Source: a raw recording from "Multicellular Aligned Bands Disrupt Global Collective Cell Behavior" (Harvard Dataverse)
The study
The authors confine primary pig aortic valve interstitial cells to microcontact-printed circular collagen islands, nominally 400 µm across, on polyacrylamide gels of about 20 kPa, and study collective cell behaviour. The archive also holds separate daily-imaging and calcium-depletion experiments; an equal island number there does not mean the same island.

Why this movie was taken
It is one of several time-lapses of untreated single islands, made to follow the cells over about a day; it was not selected for what it shows. The files are unlabelled, so cell type is inferred from the paper. Grey is phase contrast. Red, where present, is the authors' overlay, inferred to be propidium iodide (dead-cell nuclei), reportedly applied at the start; its brightness is uncalibrated and changes across the whole experiment, so it cannot show recovery or clearance of cells. 50 frames; 30 min per frame (about 24.5 h) and about 1 µm per pixel are inferred. Culture age at the start is unknown; no stimulus is recorded. The crop follows the island, and any black margins lie outside the camera field. Grey is divided by each frame's median; abrupt whole-frame focus or shading changes are artefacts.

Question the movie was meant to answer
How, if at all, do the shape, arrangement, movement and number of cells on a confined island change over about a day?

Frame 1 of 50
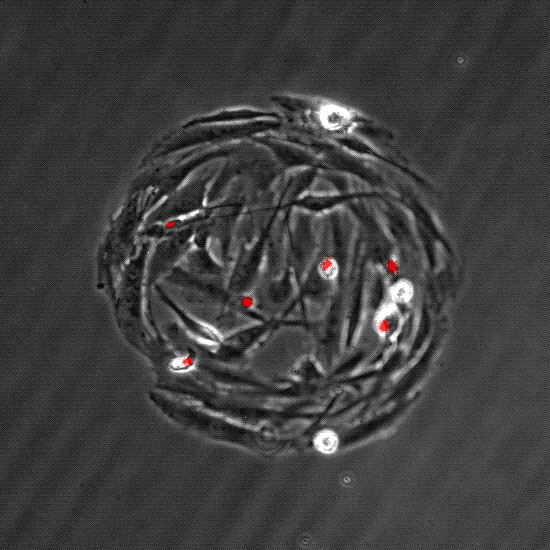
Valve interstitial cells, the fibroblast-like cells that maintain aortic leaflet matrix, are crowded here onto one disc of collagen. They grip collagen through integrin adhesions and pull on it with actomyosin; on stiff substrates many are known to become contractile myofibroblasts. The surrounding gel offers little to hold, so cells at the boundary have nowhere to spread outward, while neighbours transmit tension across the sheet. The movie asks whether this confined community rearranges, moves, divides or loses cells over about a day without added stimulus.

The island is already well populated and organised. Rim cells are long, thin and bent along the circumference, as expected when spreading and tension are guided by an adhesive edge. Interior cells point in several directions and cross one another, many running across the disc, so alignment is not shared throughout; a smooth patch in the lower interior is either uncovered collagen or a very thinly spread cell. Propidium iodide marks about six sites, indicating some nuclei in cells with failed membranes, while most cells remain spread and unmarked. Several rounded, refractile cells lack the marker, including one at the upper rim and one at the lower; they could be dividing, poorly attached or beginning to die, which later frames may separate.

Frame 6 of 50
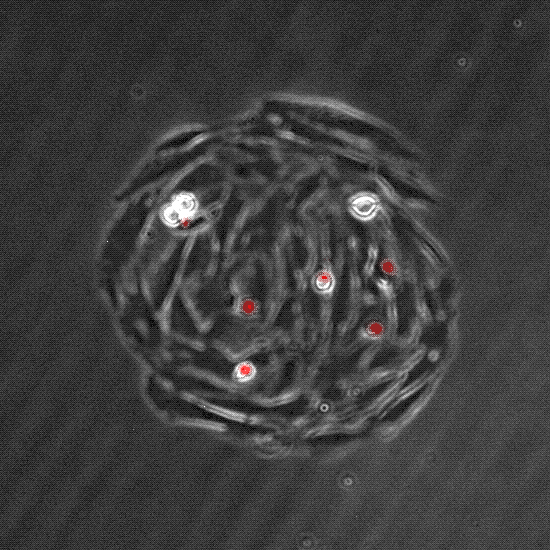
Several cells are probably dividing within the intact sheet. Left of centre, two spread cells round into lens shapes one above the other, then each is replaced half an hour later by what look like paired, elongating bodies that flatten into the layer. Mitotic cells are known to loosen adhesions and stiffen their cortex, then respread on their matrix. By now a tight, unmarked doublet at the upper left looks like new daughters, and a cell at the upper right has just rounded.

The rounded, unmarked cells at the upper and lower rim also flattened within about 1.5 h, and one beside the right-hand marked bodies became a bundle of elongated bodies in the first half hour. Dying is therefore less likely for them, which favours division or respreading.

Propidium iodide still marks six sites, so no new death is evident. One marked body at the lower left travels inward by about a sixth of the island's width, probably carried by living neighbours, while the others shift little. Rim cells keep their circumferential alignment, and cells now appear to occupy the smooth patch, although softer focus limits that reading.

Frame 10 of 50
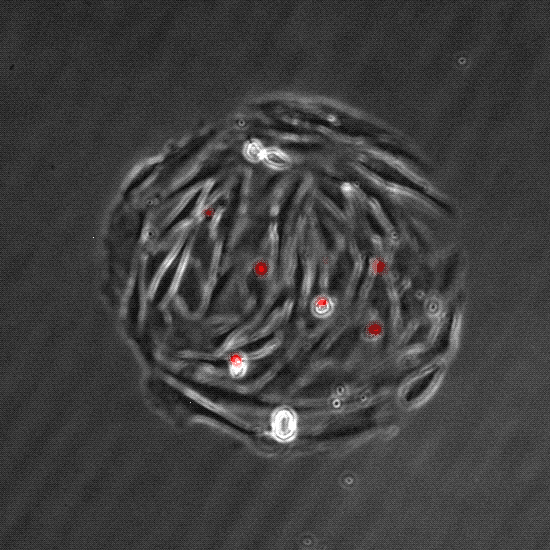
Division now looks like the main source of change in this sheet, with cells rounding at new places nearly every half hour. The rounded cell at the upper right becomes two adjoining bodies within half an hour, and these largely flatten over the next hour, strong evidence for mitosis and respreading. At the same time a cell inside the lower-right rim rounds into an oval that keeps a trailing process, then gives way half an hour later to two slender bodies side by side, probably another division. The upper-left doublet also flattens. Right of centre, another cell rounds, elongates, then rejoins the layer within about an hour, too quickly to show clear daughters. A new doublet sits near the upper rim, and a single cell has rounded at the lower rim. Cell number cannot be read reliably here.

Propidium iodide still marks the same six main sites, so none of these roundings shows detected membrane failure. Four marked bodies shift clockwise about the island's centre and the two at the right barely move: the one left of centre rises by about a tenth of the island's width while the central one moves down. Most of the rim meanwhile slips counterclockwise by about 3°. Interior and rim are probably shearing past each other rather than turning as one disc.

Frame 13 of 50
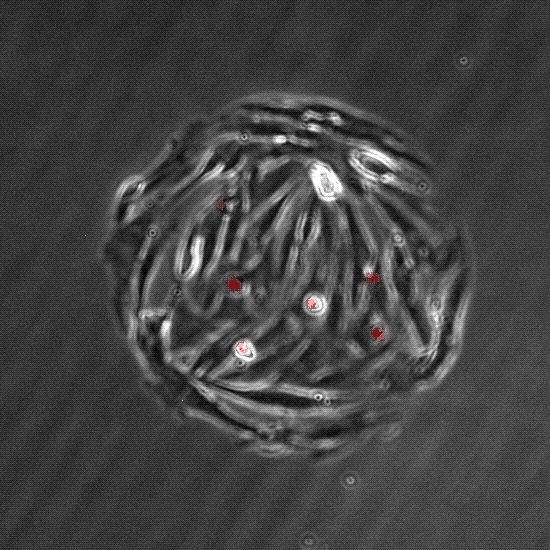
Division continues one cell at a time, and a left-side cell gives the clearest sequence so far: it thickens into a spindle, becomes a tight pair half an hour later, and by now two elongated daughters lie apart along the mother's long axis. Other work shows that rounded cells often orient their spindle using adhesion and shape cues from before mitosis, which could explain this. The lower-rim cell that had rounded splits into small bodies and flattens within an hour, and the upper doublet also respreads. A new unmarked cell has now rounded below the upper rim, with a lens-shaped neighbour possibly beginning to do so.

Upper interior cells have sharpened into a fan converging on that rounded cell, though the fan formed before it rounded. Crowding and mutual alignment beneath the circumferential rim probably shape it.

Propidium iodide still marks the same six sites. The marked body left of centre reverses its earlier upward drift, moving left and slightly down mainly in the last half hour, consistent with jostling by living neighbours.

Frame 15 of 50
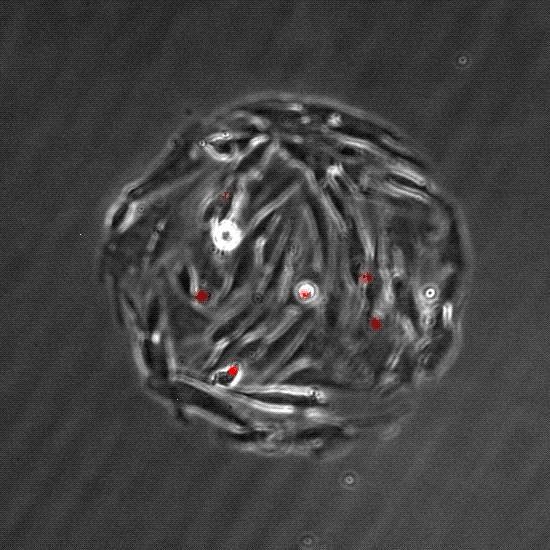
Division continues in short, staggered bursts. The lens-shaped cell beneath the upper-right rim becomes two joined bodies within half an hour, then both lengthen and flatten along the rim, confirming the earlier suspicion of mitosis. Its rounded neighbour gives way just as quickly to narrow, elongated bodies, probably respreading daughters. In the upper-left interior, an unmarked cell has rounded from an elongated shape since the last half hour and is probably entering mitosis, though detachment remains possible.

The fan outlasts that rounded neighbour, supporting its origin in the surrounding cells' alignment, but has become less symmetrical. A notch in the upper-right margin fills to a smooth arc, probably as a thin cell spreads back to the collagen edge.

Propidium iodide shows no new site. The marked body left of centre moves sharply down and left, then nearly stops, suggesting intermittent neighbour traction. The lower-left one loses its rounded outline and now adjoins an irregular dark body, possibly its own remains or a neighbour.

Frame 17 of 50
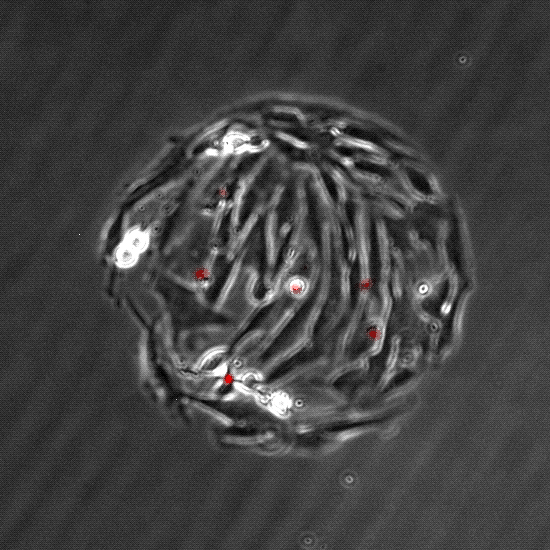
Division surges rather than trickling, with four cells rounding or splitting within an hour. The upper-left rounded cell gives way within half an hour to paired elongated bodies, then flattens, confirming mitosis over detachment. An upper-rim cell becomes a tight pair, now respreading, and a left-rim cell thickens into a lens, then a doublet. The lower cell is less certain: it rounds where long cells lay and now looks lobed and irregular, tethered by a beaded strand toward the marked body. Unmarked, it could be blebbing through cytokinesis or early in dying.

Propidium iodide shows no new site. Bright cell bodies and processes now converge on the lower-left marked body, probably neighbours anchoring or pulling there. The marked body left of centre reverses upward, mostly in the first half hour, while two on the right edge downward. This hints at clockwise shear, but earlier reversals argue against sustained rotation. Interior cells right of centre look more parallel and the fan's apex has broadened, perhaps partly because focus sharpened.

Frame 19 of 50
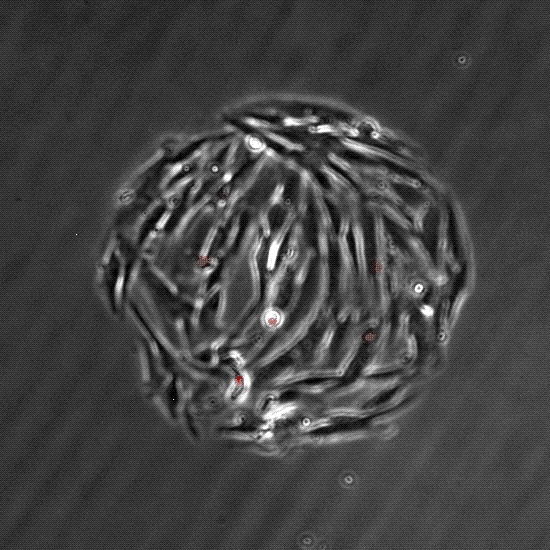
The division wave is resolving while another cell completes mitosis. The left-rim doublet lengthens within half an hour, then separates into slender bodies along the edge. Beside the lower-left propidium iodide-marked body, an arched living cell rounds into a bright doublet; half an hour later two curved bodies replace it, one hugging the marked body. They are probably respreading daughters, so a dead neighbour does not prevent division here. The lobed lower cell also flattens within half an hour without taking up marker, favouring division or respreading over death; later bright bodies there cannot be traced to it. A narrow interior cell has just thickened and may be next.

The same six marked sites remain. The central one slides about a tenth of the island's width down and left, parallel to long neighbours, probably dragged by them. The upper-right one now drifts upward, weakening the clockwise-shear hint. At the upper left the margin becomes stepped, probably as a thin edge retracts.

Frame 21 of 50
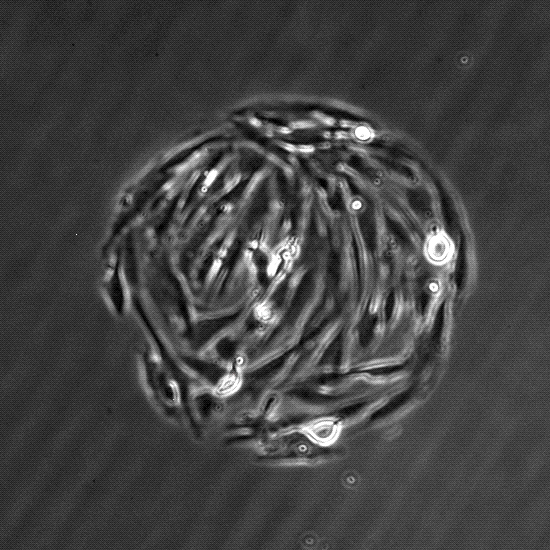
Mitosis continues, with another cluster of cells rounding. The narrow interior cell that had thickened rounds into a large, bright body with a lobed partner within half an hour, then gives way to irregular, elongated bodies. This favours division and early respreading, although its lobes make blebbing or death possible. By now one cell has rounded inside the right rim, where elongated cells lay half an hour ago, and another has drawn into a lens at the lower rim, still tethered by a tapering process. Both are probably entering mitosis. A smaller, very refractile body appears within half an hour just inside the upper-right rim and stays compact; it could be a rounding or poorly attached cell.

Beside the lower-left marked body, the two curved bodies have become one compact lens, so my reading of both as respreading daughters is less secure; one may have moved away or rounded up again.

The propidium iodide overlay fades everywhere and is all but gone, so it can no longer report deaths, and its loss does not mean clearance: the central marked body remains, now granular. The stepped upper-left margin smooths into an arc as rim cells probably respread along the collagen edge.

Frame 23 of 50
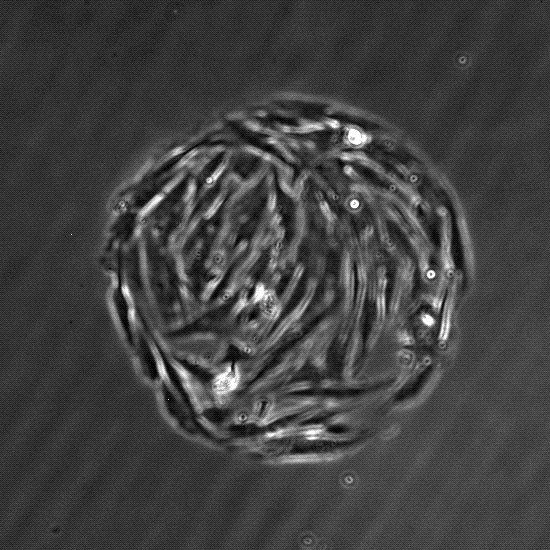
The right-rim cell completes mitosis. Within half an hour its rounded body gives way to two bodies stacked along the edge, and by now slender cells lie farther apart on the same line, so its daughters probably respread along rim neighbours. The tethered lower-rim cell becomes a small round body joined to an elongated one, then flattens, favouring division or simple respreading over death. The lobed interior bodies also flatten within half an hour, making death less likely there. By contrast, the refractile body inside the upper-right rim has stayed compact for 1.5 h without splitting, longer than the divisions seen so far, so it is more likely a poorly attached or dying cell than one in normal mitosis.

Inside the lower-right rim, two curled bodies appear abruptly, then become a small bright body and a granular one. A sudden division or a fragmenting cell could explain them; without the propidium iodide overlay I cannot tell. The long cells below them have thinned or withdrawn.

The lower-left lens has stayed compact for an hour and turned granular, so my idea of a rounding daughter weakens; degeneration is more likely. Along the lower left, elongated cells close gaps into a smoother arc, while the left margin above becomes ragged, suggesting local spreading and retraction.

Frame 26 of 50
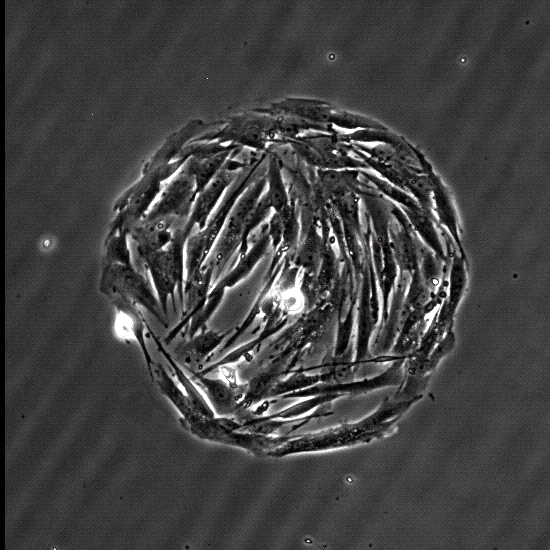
The sheet is still remodelling locally and rounding cells one at a time. At the left rim, slender cells hugging the edge persist until half an hour ago, and now one bulges past the margin as a bright rounded body, still anchored by tapering processes. A second cell has rounded beside the granular central body, also keeping a process. Both could be entering mitosis, since retraction fibres often hold rounding cells to their matrix, but detachment or death remains possible without a reliable marker.

In the left interior, a long cell swings steeper over the hour before, and a smooth gap opens alongside it, probably as neighbours pull together into strands. Abrupt refocusing makes this and other gaps look sharper, but suggests I overstated crowding: some collagen seems bare or only thinly covered.

The lower-left lens, compact for an hour, now looks small and crumpled, supporting degeneration. The refractile body at the upper-right rim stays compact until half an hour ago, about 2.5 h in all, and is now gone without a visible split; it may have detached. The curled lower-right bodies faded within half an hour, leaving their fate unresolved. The circumferential rim and the fan persist.

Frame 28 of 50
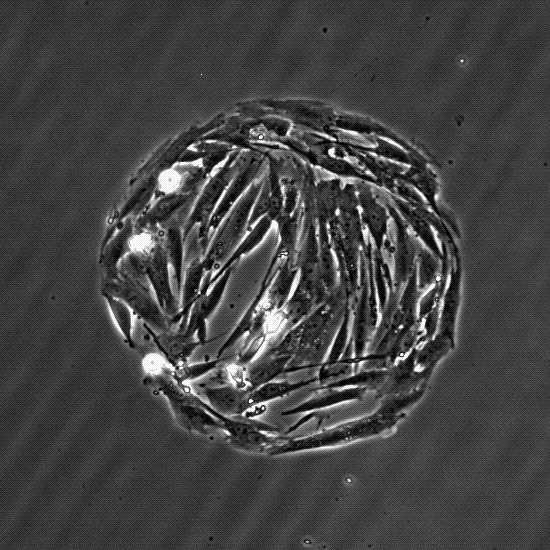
Rounding has picked up along the left side of the island, while the central cell is probably finishing mitosis. The central cell lengthens into a lobed body within half an hour, then becomes two joined, elongated bodies lying along neighbouring cells. This favours division, although the granular body beside it obscures the outline. The left-rim cell shifts up along the edge, then loses its rounded form, leaving a slender cell there; respreading makes death unlikely, but I cannot resolve two daughters.

A long lower-left cell rounds in the first half hour. By now a smooth round cell sits farther outward, beside beaded strands; it could be the same cell or a daughter. Two upper-left cells rounded in the last half hour: the smooth one suggests mitosis, while the lobed one could be in blebbing cytokinesis or dying.

The interior gap lengthens and widens between taut-looking cells, probably because they contract and bundle together faster than others spread into it.

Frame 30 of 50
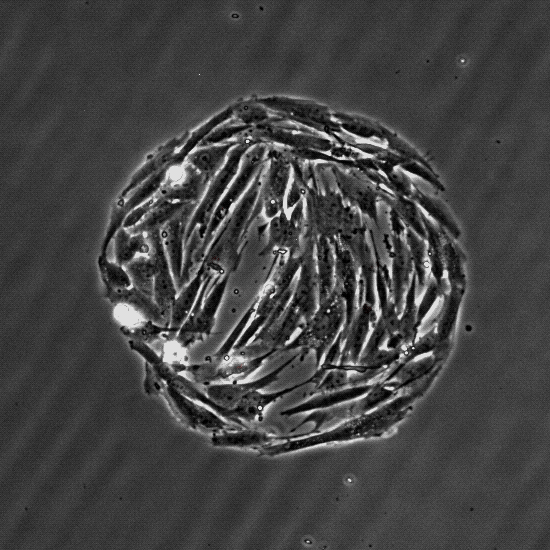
Division along the left side is resolving, while long cells spanning the interior lose their hold. The lobed left cell becomes two round bodies within half an hour, then both flatten among neighbours, strong evidence of mitosis and against my alternative of death. Its smooth upper-left neighbour stretches, then leaves a smaller rounded body, possibly one daughter not yet respread. The central pair also flattens into slender bodies along the gap. Near the lower-left rim, two cells are now rounded; one probably arose from the slender edge cell, but I cannot trace the earlier smooth round cell into either.

The diagonal cell across the gap's upper end thins, then in the last half hour loses its upper anchorage and withdraws down-left, so the gap extends upward. The long lower strand also shortens from its left end, near a second smooth gap. Probably actomyosin tension exceeds adhesion at these tips and they retract, though active migration could contribute.

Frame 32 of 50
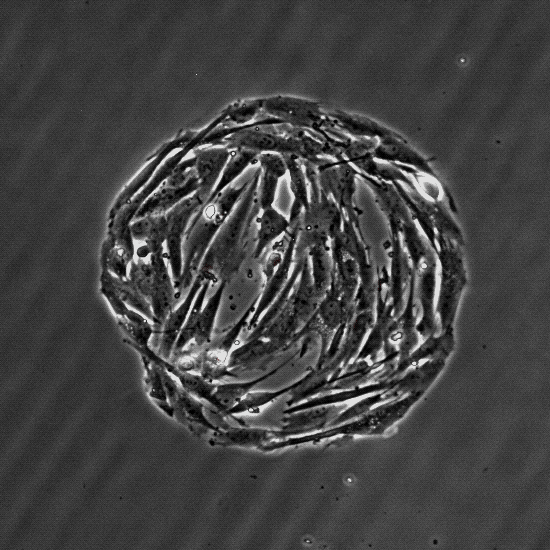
Spreading now regains some of the collagen that retraction had exposed. Over the hour, a broad, thin cell extends along the upper end of the central gap, so this opening shortens instead of continuing upward. That weakens my idea that contraction simply outpaces spreading: adhesion and protrusion probably re-cover collagen at one place while tension opens it at another. In the upper interior, neighbours part around a clear window in the first half hour and leave it open, while long cells also separate farther right.

The left-rim rounded cell flattens into an elongated body within half an hour, then blends into the edge, favouring respreading, possibly after division. Its lower-left neighbour shrinks and becomes granular beside the already marked body; early respreading or degeneration are both possible. The upper-left rounded body disappears, but a small granular body deeper inside cannot be traced to it. At the upper-right rim, a cell has just drawn into a bright lens, probably entering mitosis.

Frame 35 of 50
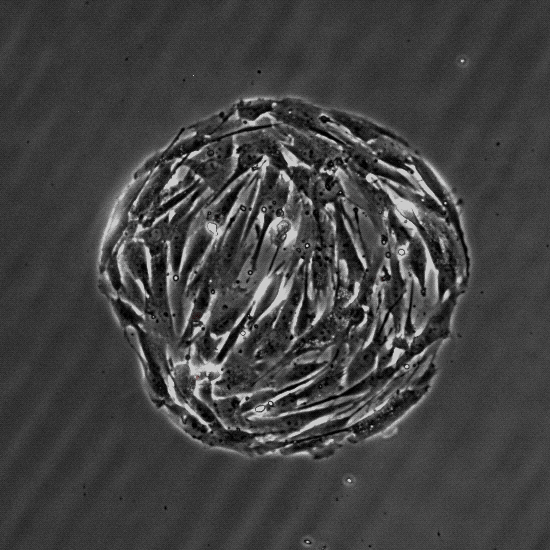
The sheet is now re-covering exposed collagen faster than tension opens it. Cells beside the upper window narrow it to a slit within half an hour and close it by the next. A broad cell with a visible nucleus spreads into the smooth lower gap, while the central and right-hand gaps shrink more gradually and keep some clear collagen. Protrusion and new adhesion probably drive this, with neighbours sliding together also contributing, so the earlier openings look like reversible remodelling rather than progressive failure of the sheet.

The upper-right rim cell confirms mitosis: its lens becomes two round bodies in half an hour, and slender cells replace them along the rim half an hour later, possibly respread daughters.

The central granular body moves upward by nearly a tenth of the island's width while the marked body left of centre slides down, mostly in the last half hour. Such opposing drift again suggests local traction. At the lower left, the granular bodies merge into one bright mass, then look crumpled, favouring degeneration over respreading. The lower-right margin becomes notched, probably by local retraction.

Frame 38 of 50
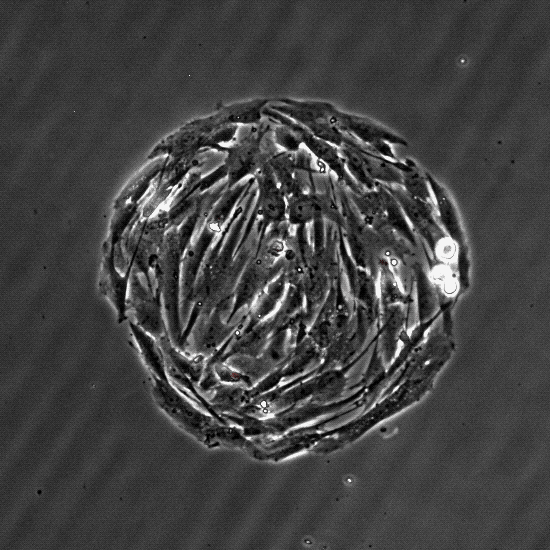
Division surges again, with sites across the island rounding within the same half hour. Near the centre, a long cell becomes an oval, splits into two bodies along its former axis half an hour later, then slender cells replace them, strong evidence of mitosis. At the lower left, a smooth rounded cell appears where I favoured degeneration, becomes a doublet and flattens. That crumpled mass therefore probably included a living cell; the propidium iodide-marked remains slide inward by about a tenth of the island's width, perhaps displaced by neighbours.

Inside the right rim, a cell rounds first, but now a round body lies above a lobed pair. The original could have persisted beside a newly dividing neighbour, or its daughters could be among them.

Faint marker is detectable again, as specks that fit bodies already marked at the start, with none clearly elsewhere. No new death is evident, though so weak an overlay could miss one. In the upper interior, cells part in the last half hour around clear collagen crossed by thin strands, probably retraction fibres, while the lower-right notch fills as cells respread. Opening and re-covering thus continue together.

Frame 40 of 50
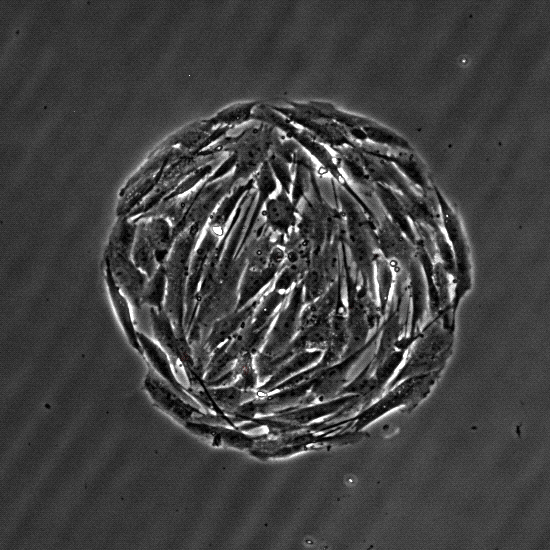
Two neighbouring cells finish division about half an hour apart inside the right rim, settling the earlier doubt. The upper round cell splits into a tight pair in the first half hour while the lobed pair below it flattens into bright, elongated bodies. By now all the rounded bodies have given way to slender cells along the rim. The lobed pair was therefore probably a separate mitosis already further along, and respreading again follows the alignment of nearby cells.

In the upper interior, a broad cell thins and spreads, and the narrow clear slits below it close in the last half hour. Its neighbour instead becomes a compact, dark body, probably contracting or losing spread area. The clear window to their upper right persists, so re-covering remains local.

At the left edge, a long cell comes to line a smooth arc while a notch appears farther down, consistent with spreading and retraction side by side. The lower-left marked remains drift slightly and turn upright between living cells, probably squeezed by them; the faint marker cannot date any death.

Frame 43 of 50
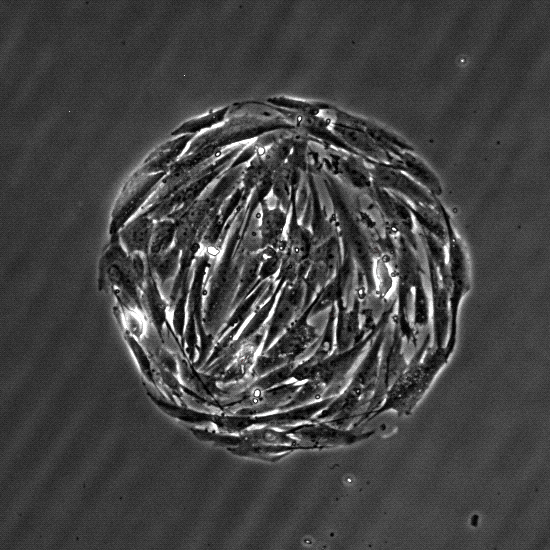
Mitosis continues around the periphery. Where a spread cell lay inside the lower-right rim, a tight doublet appears within half an hour and has already flattened by the next, strong evidence for division. A lower-left cell then rounds with a dark bar across its middle, probably a metaphase plate, and gives way to slender cells in the last half hour. Farther up the left rim a bright, tapered cell appears; it could be a newly rounding neighbour, or the same cell or its daughter displaced upward. Inside the right rim, a slender cell has thickened into a lens and is probably entering mitosis.

The fan reorganises mostly in the last half hour: its apex shifts rightward and long cells now arc beneath the upper-left rim, probably as neighbours pull and realign together. In the left interior a faintly propidium iodide-marked body climbs by about a tenth of the island's width in the first hour, probably carried by the cells around it. The compact dark cell narrows and blends into its neighbours as nearby slits shrink, so its contraction was not clearly degenerative. The left notch fills while a new one opens at the lower right, so edge spreading and retraction still coexist.

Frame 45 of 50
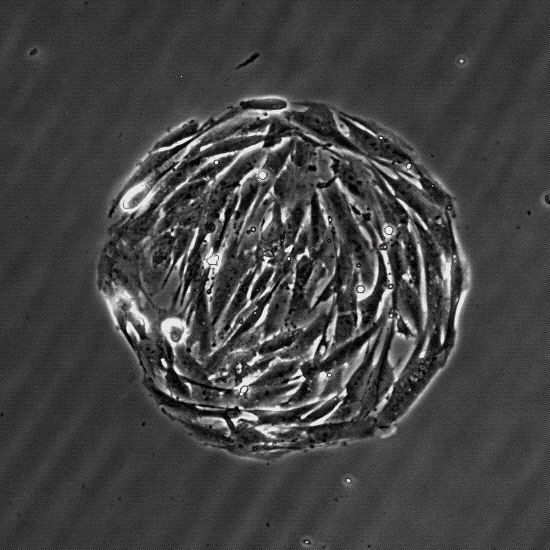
Division stays active on the left side of the island. The tapered left-rim cell rounds fully in place within half an hour, then gives way to an irregular pair of lengthening bodies along the edge. This favours a newly rounding neighbour over a daughter of the earlier division, since a daughter would be unlikely to re-enter mitosis so soon. A second cell rounds just inward in the first half hour and stays compact with a dark inclusion; it is probably still in mitosis, though early death remains possible. Beside it a smooth patch of collagen opens, probably because rounding withdraws spread area faster than neighbours can replace it. In the last half hour a cell beneath the upper-left rim draws into a bright lens. The right-hand lens disappears within half an hour into slender cells without a visible doublet, so division there is unproven.

At the upper rim, a dark cell shortens and slides counterclockwise along the edge, probably following the collagen boundary, while most of the rim elsewhere shifts slightly clockwise. A broad, thin cell spreads below the fan's apex in the last half hour, and the lower-right notch fills, but a clear gap persists nearby inside the right rim, so opening and re-covering still balance locally.

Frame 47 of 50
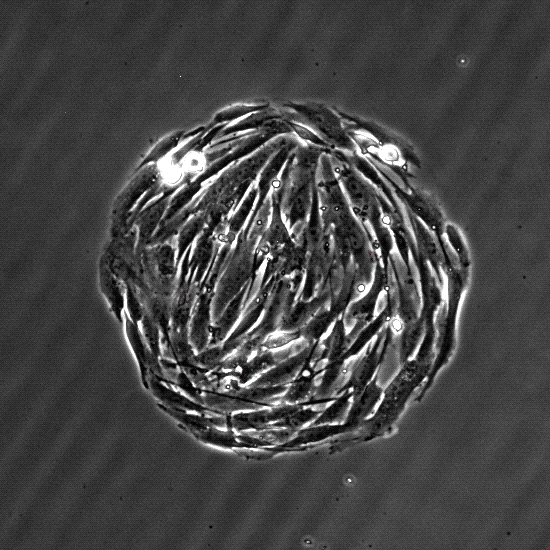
Division shifts from the left rim to the upper flanks as the earlier left-side cells respread. The irregular left-rim pair flattens into slender edge cells within half an hour. Its inward neighbour with the dark inclusion shrinks to a small crescent, then blends into the sheet, which weakens my suggestion of early death, though no doublet shows. The upper-left lens rounds in the first half hour as a nearby cell brightens and thickens. Two rounded bodies now touch there, either both cells in mitosis or daughters of the first. At the upper right, a cell draws into a lens, then a round body beside a bright partner, probably mitotic.

The broad cell below the fan's apex narrows again between long neighbours, so that spreading was short-lived. The right and lower-right rim slides clockwise by about 5° in the hour, roughly 14 µm along the edge, while a short, dark cell at the top keeps sliding counterclockwise and the left rim barely moves. This is coordinated streaming of one part of the rim, not rotation of the whole island. Beside the persistent right-hand gap, a small refractile body appears where a dark cell lay, possibly a shrinking cell or debris.

